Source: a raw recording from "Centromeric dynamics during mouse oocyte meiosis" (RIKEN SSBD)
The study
Confocal time-lapses of mouse oocytes in meiosis, covering SUMO, the PIAS proteins (SUMO ligases), Sgo2 and PP2A at centromeres, and centromeric cohesion.

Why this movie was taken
The file name marks it as a PIAS1 localisation recording for Fig. 1B. It is one of several oocytes filmed with mEGFP-PIAS1, alongside others with PIAS2 or PIAS3, apparently so that the ligases could be compared. No drug or other treatment is stated. Left panel: fluorescence, a maximum projection of 17 planes 1.5 µm apart; green is mEGFP-PIAS1, magenta is not named but is probably H2B-mCherry (chromosomes). Right panel: transmitted light, middle plane only. 0.128 µm per pixel, 33 µm field. 220 frames, about 2.99 min apart, 0 to 655.8 min; the stage at time 0 is not recorded. Of these, 113 frames are missing and black. Projection flattens depth, so overlapping signals need not be at the same place. Jumps of the whole field are probably re-centring. Images are smoothed, gamma 0.8, with one fixed contrast per channel for this movie, and bleaching is uncorrected, so brightness is not a direct measure of protein amount.

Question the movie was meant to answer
Where is PIAS1 in the oocyte relative to the chromosomes, and does its distribution change over time during meiosis?

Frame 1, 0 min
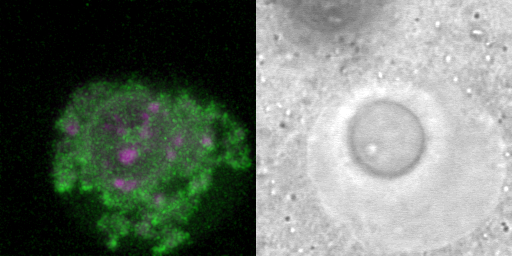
This is a fully grown-looking mouse oocyte held in prophase I. Its homologous chromosomes are still enclosed in the germinal vesicle, the large nucleus about 25 µm across, which contains a single dense nucleolus about 10 µm wide. In such oocytes, high cAMP keeps CDK1 inactive. When that block lifts, the germinal vesicle breaks down, the chromosomes condense and a spindle forms. The homologues then separate, while Sgo2–PP2A protects cohesion at the centromeres. PIAS1 is a SUMO E3 ligase, and mEGFP-PIAS1 should show where it could act on chromosomes through these steps.

The oocyte has not yet resumed meiosis visibly: the nuclear boundary and nucleolus are both intact in transmitted light. PIAS1 is strongly nuclear, with very little in the cytoplasm. It is concentrated in ragged, lobed patches that the probable H2B marker shares, so most of it is probably bound to decondensed chromatin. The gaps between the lobes are not empty: they hold a haze about a third as bright as the patches but well above the cytoplasm, so a smaller pool probably floats free in the nucleoplasm. The probable H2B marker also forms scattered clumps, likely chromocentres where pericentromeric heterochromatin gathers, some of them over or near the nucleolus. PIAS1 is not enriched in these clumps, although the projection cannot settle whether it is inside them.

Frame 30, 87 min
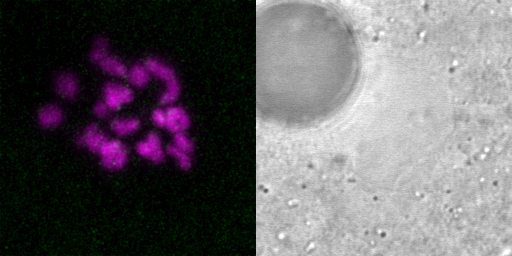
The oocyte has resumed meiosis: the germinal vesicle has broken down and its chromatin has condensed into compact bodies, probably bivalents, each a pair of homologues held together by crossovers and arm cohesion. The nucleus and its large nucleolus are still intact at 24 min; by 30 min the nuclear boundary has lost its sharp outline and only a small round body, probably a nucleolar remnant, remains. A granule-poor zone still marks the former nucleus around the chromosomes. The dark sphere beside it is not the nucleolus, since it already lay outside the nucleus at the start; it may be an injection oil droplet.

PIAS1 leaves the chromatin after the nucleus opens, not with it. At 30–36 min it still lines the thickening strands at half or more of its starting brightness, which supports chromatin binding, since a free nuclear pool should disperse quickly. It then falls steeply and is almost gone by 54–63 min, as the strands become compact. Release followed by dilution into the far larger cytoplasm could explain this, perhaps driven by CDK1 phosphorylation, but degradation would look similar. At 81–87 min very faint patches show again on some bivalents, without a clear centromeric pattern. The probable H2B signal strengthens, probably through compaction plus continued reporter synthesis.

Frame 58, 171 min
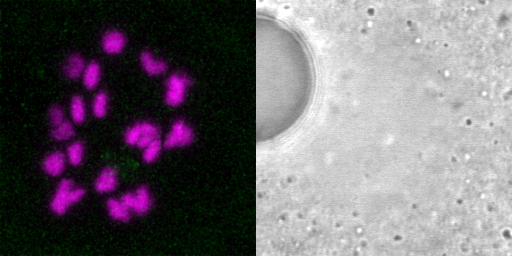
The bivalents are in what is probably prometaphase I: they have become compact and separate, and have moved outward from a crowded cluster into a loose ring. Most of this spreading is done by 129 min, when the set spans about 24 µm; by 156 min an open centre is evident, and the span then stays near 25 µm to 171 min. Only about a dozen bodies can be picked out until 150 min, some of them dim, so part of the set probably lay outside the imaged depth or was overlapped, and the ring is not the whole set. In other mouse oocytes, chromosomes congress along the surface of a ball-shaped spindle and form a prometaphase belt around its future equator before they biorient [PMC12457643]. That probably happens here, and the broad granule-poor zone fits a growing spindle, although microtubules are unlabelled. The long curved bivalent shortens, so compaction continues.

The last faint PIAS1 patches on the bivalents fade by 105 min. From 129 min PIAS1 instead gathers in one place off the chromosomes, among the bivalents toward one side of the set. It is barely detectable at first, persists through every later frame and by 156–171 min is a cluster of small spots about 2 µm apart. This looks more like a group of microtubule-organising centres than a diffuse spindle pool, but no spindle marker confirms it. It could be recruitment of the dispersed pool or newly made reporter.

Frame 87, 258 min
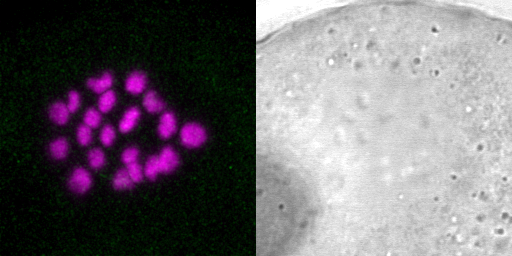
The bivalents are probably in late prometaphase I, with spindle forces gathering them. Between 186 and 225 min many look elongated and roughly parallel, as expected if kinetochores are pulling homologues toward opposite poles while chiasmata and arm cohesion hold them together. The outlying bivalents have rejoined the others by 213 min; the set shrinks from about 25 to 16 µm along its original long axis, though it still spans about 21 µm the other way at 258 min. About 20 bodies can now be made out, matching the mouse's 20 bivalents, so the homologues have not separated. Many now look rounder, perhaps because the group is seen partly along the spindle axis; projection leaves tilting as an alternative to true congression.

PIAS1 still forms no clear chromosomal foci, but its off-chromosome signal becomes two-sided. The cluster on one side tightens into a compact focus by about 219 min. A second signal is hinted at on the opposite side from 189 min and is a compact focus by 240. From 240 to 258 min the two persist on opposite sides of the group, about 10–14 µm apart, and are fainter at 258. In mouse oocytes, fragmented acentriolar organising centres are sorted and merge into two poles [PMC4501430]; PIAS1 is probably marking the forming spindle poles, although no pole marker is present.

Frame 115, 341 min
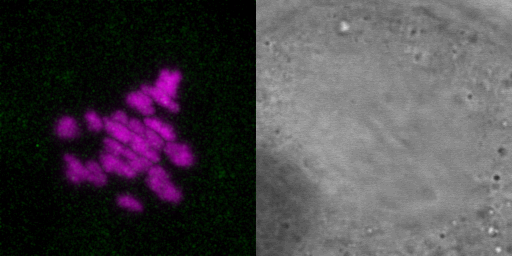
The bivalents come under a shared axis of tension, as expected in late prometaphase to early metaphase I. The order is visible: at 290–317 min the central bivalents stretch first and lie side by side, while many at the rim stay compact. By 341 min most are elongated and parallel; clearly side-on ones reach about 6 µm, against roughly 4 µm for many at 258 min. In other mouse oocytes, too, bivalents in the inner region of the equator stretch earlier than outer ones as the spindle elongates [PMC12457643]. Faint streaks run the same way through the granule-poor zone, probably spindle fibres.

Several bivalents still lie outside the central group, so alignment is incomplete or partly obscured by projection. No two chromosome sets have moved apart, so anaphase I has not begun.

PIAS1 still forms no clear chromosomal foci. Its two faint foci persist on opposite sides of the set, and the line joining them turns together with the bivalents, matching their stretch axis within a few degrees at 332–341 min. This strongly favours spindle poles over stray aggregates. The foci move from about 10–12 µm apart at 275–287 min to about 24 µm at 332 min, consistent with spindle elongation and with the axis tilting into the image plane; projection cannot separate the two.

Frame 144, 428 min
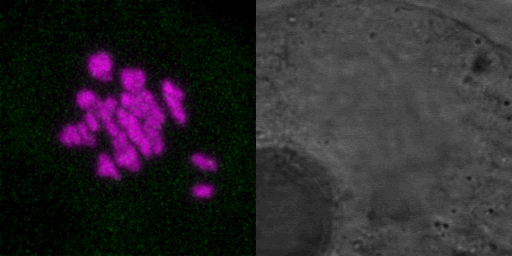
The oocyte remains in metaphase I-like tension without entering anaphase, and individual chromosomes leave the plate. At 356 min the bivalents form their most ordered plate so far, parallel and matched by fine spindle-like streaks. The shared axis then turns about 20°, while many bivalents stay stretched, so homologues are still pulled apart against cohesion.

From 362 min a small body pulls off one face of the plate, and by 365 min a second small one has left the opposite face. At 374 min each is about 12 µm from the plate centre, one near each probable pole. The first moves back and merges with the plate by 383 min; the other is closer to the plate by 395. At 407–413 min two small bodies appear together beyond that second face, and by 428 they are separate, each about 3 µm long. Each carries less H2B signal than an average bivalent, so they could be two univalents from one bivalent or two small bivalents with unstable attachments; gaps in the record prevent a full track. Univalents are known to move from one end of the oocyte spindle to the other, but a few misaligned chromosomes provoke only a weak checkpoint response [PMC3898714], so they need not delay anaphase much.

PIAS1 shows no chromosomal foci. Its two probable pole foci can still be followed, more faintly, to 356 min, about 25 µm apart, and are lost after that. Its faint haze drops beyond the oocyte edge, consistent with a dilute cytoplasmic pool, although autofluorescence could contribute.

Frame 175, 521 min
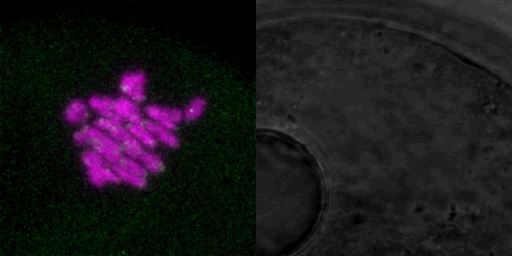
PIAS1 is returning to the chromosomes while the homologues are still joined. A weak excess of mEGFP-PIAS1 over the surrounding cytoplasm is detectable on the bivalents from about 449 min, faint speckles by 473, and clearer, more widespread ones at 521. Some lie near the pole-facing ends, where the centromeres of telocentric mouse chromosomes should be under tension, but others lie along the bodies, so this is not a purely centromeric pattern. Patchiness, and an H2B signal that stays level throughout, argue against simple bleed-through. Renewed binding could reflect a shift in kinase–phosphatase balance or newly made reporter. The single bright dot on an outlying body may be noise.

The stray bodies are recovered meanwhile. One shows at 449–464 min and two from 473 to 488, still far out toward one side; by 497 they lie side by side and nearer the plate, and at 500 they join in a V. At 521 neither is isolated, and one small body sits at the plate's edge, so late congression is likely. Their pairing would fit two partner homologues as well as two small bivalents. The bivalents remain stretched and parallel; between 428 and 449 min their axis turns back by about 25°, reversing the earlier rotation. No sets have separated: the oocyte is still in metaphase I.

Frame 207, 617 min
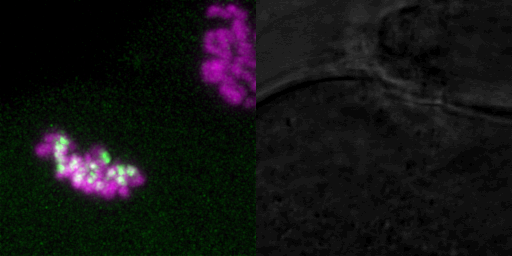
The oocyte goes through anaphase I and divides asymmetrically. Loss of arm cohesion would release the homologues while centromeric cohesion keeps sister chromatids paired. The plate is splitting at 527 min, so anaphase begins between 521 and 527, about 8.3 h after germinal vesicle breakdown, close to the roughly 8 h usual in mouse oocytes [PMC12436617]. At 530 min two sets are about 13 µm apart with a few chromosomes trailing between them; by 542 they are about 21 µm apart with no obvious laggards, and by 560 about 29 µm, with one set under a bulging cortex. By 569 min that set sits in a first polar body. The oocyte's set remains condensed, as expected when it enters meiosis II without rebuilding a nucleus.

PIAS1 speckles brighten on both sets as they separate, some along the pole-facing edge. From 569 min the two sets diverge: on the oocyte's chromosomes PIAS1 strengthens into discrete foci about 1 µm wide by 617, while on the polar body's it fades by about 596, although their probable H2B signal stays bright. The foci are probably pericentromeric, where Sgo2–PP2A protects sister cohesion. The polar body's cytoplasm may supply little PIAS1. Falling CDK1 activity could favour binding during exit from meiosis I, but cannot alone explain this asymmetry. A crescent of PIAS1 at the division boundary, faint at 569 min and clear at 575–584, is probably on midbody microtubules; it is dim by 596 and gone by 617.

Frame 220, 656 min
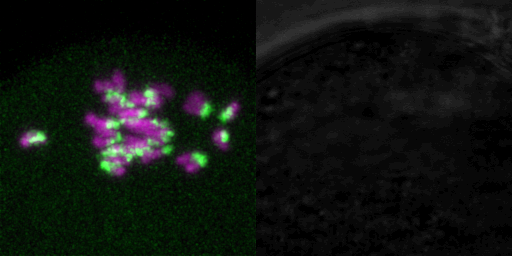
The oocyte is probably in prometaphase II, with a new spindle spreading the chromosomes it kept. Their compact, curved mass loosens by 632–635 min and opens into separate, partly parallel chromosomes by 650. From 647 min single chromosomes leave the group in both directions along the axis on which the others lie parallel. By 656 min five small bodies lie outside it, four on one side and one on the other, three of them about 5–6 µm beyond its edge. The lone one has drawn about 5 µm clear in some 6 min, so alignment is getting worse rather than settling. On the more crowded side, several carry PIAS1 at the end facing away from the plate, as expected if their centromeres are led toward the nearer pole. One that points outward at 650 has swung sideways by 653, perhaps as unstable kinetochore attachments are corrected.

This supports a pericentromeric reading of PIAS1. On several chromosomes it caps one end or marks where two splayed arms meet, as expected for telocentric sister chromatids joined only near their centromeres, although on others it runs along more of the body. SUMO ligase activity there could modify topoisomerase II or cohesion-protecting proteins, but neither is shown. Some smaller bodies could be lone chromatids; projection cannot settle this. No sets have separated, so anaphase II has not begun when the recording ends.

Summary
In mouse oocytes, homologues held together by crossovers and arm cohesion separate at meiosis I, while protected centromeric cohesion keeps sister chromatids paired for meiosis II. This oocyte began in prophase I, with mEGFP-PIAS1 mainly in chromatin-like patches inside an intact germinal vesicle. The nucleus broke down between 24 and 30 min; PIAS1 stayed on the chromatin at first and was almost gone by 54–63 min. The bivalents spread into a ring by 171 min, then stretched from the centre of the group outward and shared one axis of tension by 341 min, presumably from spindle microtubules, which were unlabelled. Meanwhile faint PIAS1 gathered off the chromosomes from 129 min and resolved into two foci, probably spindle poles, that moved to about 24 µm apart by 332 min. Small bodies left opposite faces of the plate from 362 min and were largely recovered by 521. PIAS1 began returning to the still-joined bivalents from about 449 min. Anaphase I began between 521 and 527 min, and a polar body was evident by 569 min. PIAS1 then strengthened into foci on the oocyte's chromosomes by 617 min. By 656 min these chromosomes had spread, probably in prometaphase II, with five small bodies outside the main group.

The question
PIAS1 does change its distribution. It is chromatin-associated in the germinal vesicle (0 min), without clear chromosomal foci through most of meiosis I (171 and 341 min), faintly speckled on late metaphase I bivalents (521 min), and concentrated in chromosomal foci in early meiosis II (617 and 656 min). The movie shows this sequence clearly for this one oocyte, and a second PIAS1 oocyte of the set shows the same loss, return before anaphase I and meiosis II foci. From 129 to 356 min a small amount also sits off the chromosomes, at first on one side and then in two foci whose axis follows that of the bivalents; these are probably spindle poles, and similar foci appear in that second oocyte, but no pole marker confirms them. The finer chromosomal location is answered only partly: foci at chromosome ends and at the junctions of splayed arms suggest pericentromeres, but no centromere marker is present. Missing frames blur exact timing, and reporter synthesis or bleaching prevents brightness from measuring protein amount.

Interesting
1. PIAS1 foci persist and strengthen on the oocyte's chromosomes but fade from the polar body's between 569 and 596 min. Binding may depend on cytoplasmic supply or meiosis II kinase activity. The difference is fairly certain, and the polar body of the second oocyte also lacks foci; the cause is not known. Photobleaching recovery in each compartment, with endogenous PIAS1 staining, would test supply and exchange.

2. PIAS1 begins returning more than an hour before anaphase I, so homologue separation, and probably the fall in CDK1 activity that accompanies it, is not required for rebinding. I am fairly sure, because the rise is steady and recurs in the second oocyte. Reporter accumulation is an alternative; a photoconvertible PIAS1 would distinguish old from new protein, and oocytes held in metaphase I would show whether binding continues to rise.

3. Small bodies sit near opposite poles at 365–380 min, then together on one side from 407 min, and small bodies lie apart again at 656 min. A bivalent that came apart into univalents would fit the first episode, and unstable attachments could explain either; anaphase I was not obviously late, about 8.3 h after nuclear breakdown. Expressed PIAS1 might contribute, but a link between the episodes is speculative. Complete tracking with kinetochore markers, chromosome spreads and controls lacking PIAS1 expression would test this.

